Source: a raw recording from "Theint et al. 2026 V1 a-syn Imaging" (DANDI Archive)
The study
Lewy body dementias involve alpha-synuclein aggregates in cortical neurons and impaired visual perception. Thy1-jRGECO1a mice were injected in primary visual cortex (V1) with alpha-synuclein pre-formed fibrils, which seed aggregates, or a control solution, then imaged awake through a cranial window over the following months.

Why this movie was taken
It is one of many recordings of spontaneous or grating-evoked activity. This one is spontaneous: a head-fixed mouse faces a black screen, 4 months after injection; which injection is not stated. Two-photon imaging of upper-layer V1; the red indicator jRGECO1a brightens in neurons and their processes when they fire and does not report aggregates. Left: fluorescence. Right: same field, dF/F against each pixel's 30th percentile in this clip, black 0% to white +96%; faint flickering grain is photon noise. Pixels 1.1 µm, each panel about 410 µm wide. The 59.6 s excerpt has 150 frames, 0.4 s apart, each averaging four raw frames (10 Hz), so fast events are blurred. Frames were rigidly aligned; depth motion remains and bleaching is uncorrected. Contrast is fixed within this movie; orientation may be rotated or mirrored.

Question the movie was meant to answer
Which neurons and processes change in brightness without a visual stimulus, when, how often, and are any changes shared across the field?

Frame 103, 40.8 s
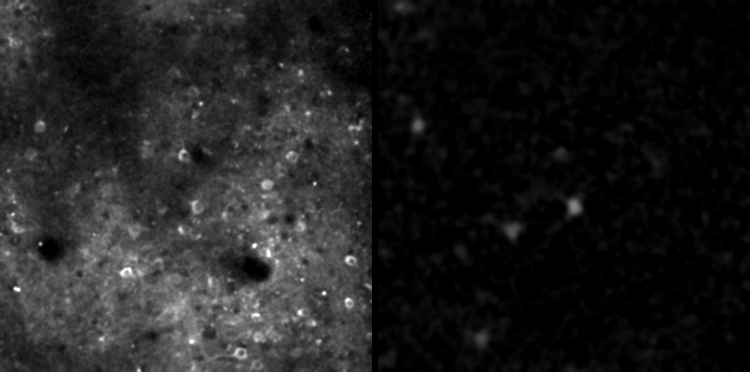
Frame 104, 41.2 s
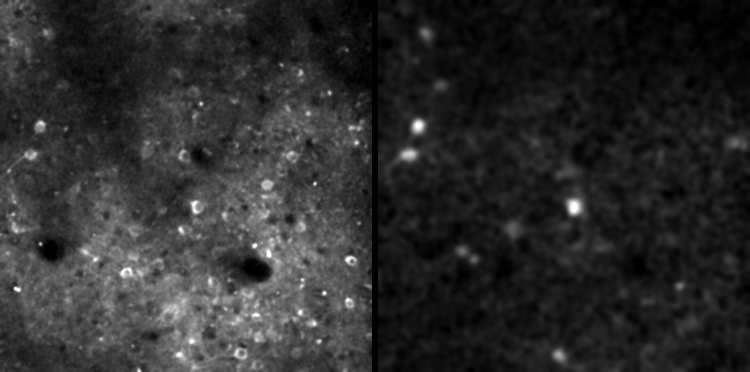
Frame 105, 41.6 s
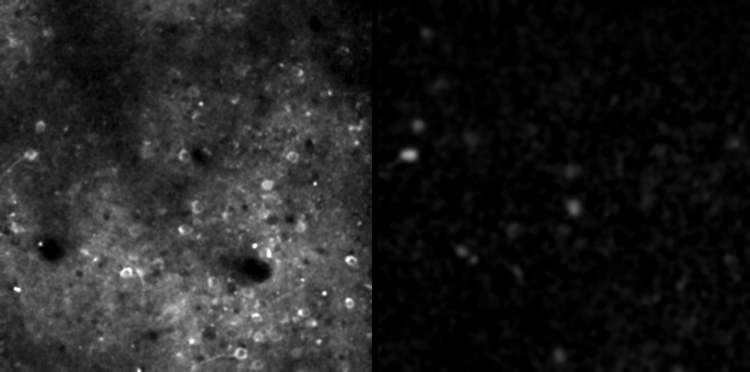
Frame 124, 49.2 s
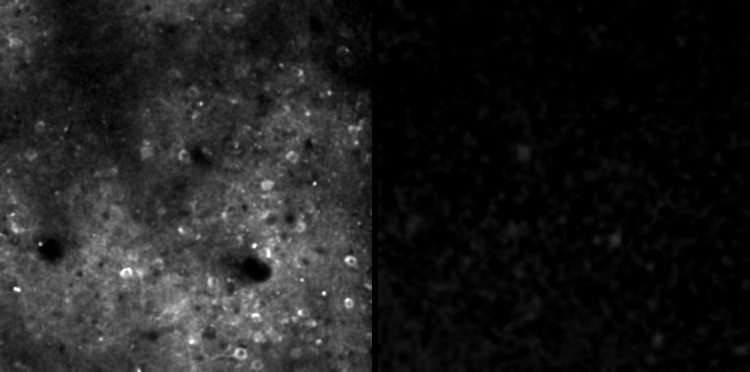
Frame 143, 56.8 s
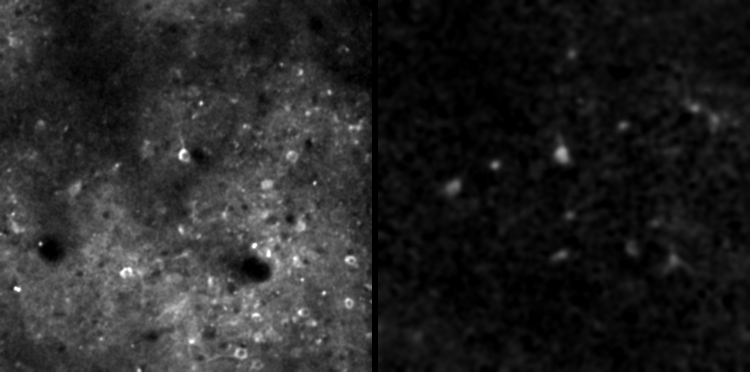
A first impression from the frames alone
Two field-wide rises of equal size recruit different leading neurons. Seen: the felt rises about 8% at both 41.2 and 59.2 s. The 41.2 s event, with steady tissue, is led by the edge cell, its neighbour and the mid-field soma, with the distant cell and ring soma absent. The 59.2 s event, with jitter, is led by the distant cell and ring soma, with the first group not strongly raised. The absence at 41.2 s is notable because the distant cell is the most active neuron in the clip and had fired at 39.2 s. Inference: the felt level does not define one network state. At least two sets of cells may ride on similar neuropil rises, perhaps separated by movement state. With only two large events this could be chance.

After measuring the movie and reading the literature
Similar field-wide brightenings, different active brain cells
In an awake mouse's visual cortex, two similarly large field-wide brightenings came with different strongly active neurons, but across 11 such rises the two groups were partly mixed and only one rise showed the second group firing together, so two kinds of network event are not demonstrated.

What could not be tested comes first. There is no running, pupil or face record, so whether these events differ in movement state is unknown. The edge group fires together at one field peak, so no link between group and event type can be established from this clip.

The observation is in the pixels. The median pixel rose 10.1% at 41.2 s and 11.3% at 59.2 s, and 8.4% and 9.9% with detected cells masked. At the first, an edge cell and a mid-field soma rose over 80% while the distant and ring cells stayed at baseline; at the second the reverse. Of 60 cells, 8 and 6 exceeded 20%, none in both frames; a looser window shares two. Duration differs: one frame against at least four.

The two-ensemble reading fares less well. Of 11 field peaks, distant and ring fire together at five and edge and mid-field at one. At four of 11, members of both groups are active within a frame of each other, the mixing that the first reader said would refute the idea. The absence at 41.2 s is ordinary: distant and ring are both silent in half of frames. Overlap between peaks is at chance in three of four movies; the fourth, mouse 627, is slightly above it. The test found two inserted alternating sets in 60 of 60 trials, though these were fully recruited.

Recruitment is not wholly indifferent to the field either. Nine of 60 cells follow it and five oppose it, and the field follows summed somatic activity. Distant and ring are a genuine pair, third of 1,744 by correlation here and first in the same-field gratings movie. Their bouts go with small image displacements in both movies, but remote strip jitter agrees in only one. Movement or arousal is an inference.

Could the data handling have made this? Four-frame averaging hides order below 0.4 s, and the excerpt cuts the second event. Focus change may add to the 59 s rise. Vessel lumens are floor-clipped and useless as a control; a fine-structure test rejects pure gain change at frame 104 (4.4% against 8.8%) but not a partial one. None of these would exchange which somata brighten strongly.

The principle is known: V1 neuropil is shared across hundreds of micrometres while individual cells largely filter it out (PMC5519560), and spontaneous patterns divide by running or sitting with changing subsets (PMC11706777). The source paper could not be opened. Treatment is undisclosed, so nothing here bears on alpha-synuclein.

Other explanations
1. Two event types with dedicated ensembles, split by movement: about 10%. For: 0 frames with both pairs complete; distant-ring pairing recurs. Against: zero overlap occurs in 40% of independent shifts; mixing in 4 of 11 peaks; edge+mid-field in 1 of 11 and 0 of 10 under gratings. The exact post-hoc pattern has shift probability 0.005, but was chosen after looking.
2. Depth or focus change contributing to the 59 s rise: about 40% as a contributor, under 10% as sole cause. For: dim areas rose 13-14%, brightest class 6% (frame 104: 9-12%); fine static structure rose 1.5% while its field rose 8.2%. Against: added out-of-focus calcium light gives the same pattern, frame 104 also lagged (4.4 v 8.8%), and somata over +100% with dendrites are not explained by focus.
3. Laser or detector gain as the cause: under 5% sole cause, partial contribution at frame 104 not excluded. Pure gain predicts static structure to rise as much as the field; over 150 frames the slope was 0.23, and at 104 +4.4% against +8.8% (quiet sd 1.2%). The vessel test is void (floor clipped).
4. Spill from detected cells into the whole-field median: minor; 8.4 and 9.9% remain after masking.
5. Processing: four-frame averaging blurs order below 0.4 s and makes bursts seem simultaneous; rigid alignment cannot remove depth motion; the per-pixel 30th percentile baseline scales amplitudes; the excerpt ends inside the second event and limits counts to two headline rises. None would swap which somata brighten by over 80%.
6. Alpha-synuclein effect: cannot tell, treatment undisclosed.

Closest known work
Nearest, opened: PMC5519560. Mouse V1 L2/3 neuropil is highly coherent across at least 200 um while cell-to-cell correlations are near zero, and cells 'filter out' most of the shared component. Same: one field-wide neuropil signal, weak and differing somatic participation. Differs: OGB/GCaMP6s, mostly noise correlations during gratings. Left as new: only this example with jRGECO1a and a black screen; no new principle.
PMC11706777 Rastermap (opened): spontaneous patterns roughly of two classes, running or sitting, with different subsets at different times. Same idea as movement-split sets; differs in 34,086 neurons across sensorimotor cortex and measured behaviour.
PMC8376248 (opened): recurring spontaneous L2/3 ensembles, cells positively or negatively locomotion-correlated; neuropil subtracted rather than used as event marker.
PMC5030095 (opened): 28% of V1 excitatory neurons locomotion-responsive in darkness; compatible with a movement-linked minority.
PMC8643497 (opened): striatal fibril seeding raised whisking-associated pair correlations in S1, not stationary ones; different question.
Abstract only: PMC13171287 (choristers and soloists), PMC8853659 (diverse arousal coupling), PMC7318612 (z-motion artefacts with motor behaviour).

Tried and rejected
Vessel lumens as a gain and offset control: withdrawn, floor-clipped, replaced by the fine-structure gain test. Blaming mouse 627's overlap on its opening frames: withdrawn, it largely persists (p 0.057). Calling edge-mid-field untestable under gratings: narrowed; the correlation ranks 14th of 1,744 (r 0.32), but the mid-field cell exceeds 20% in one frame only. Whole-image strip jitter against distant+ring (r 0.42): not trusted, since the bright cells lie in the registered strips; remote strip jitter is null in the main movie. Absence of the distant cell at 41.2 s as notable: rejected. Removing distant+ring from the overlap test leaves 0.095 v 0.059, p 0.07: some weak repetition among the other cells cannot be ruled out. All-pair correlation reproducibility between same-field movies: r 0.29, modest.

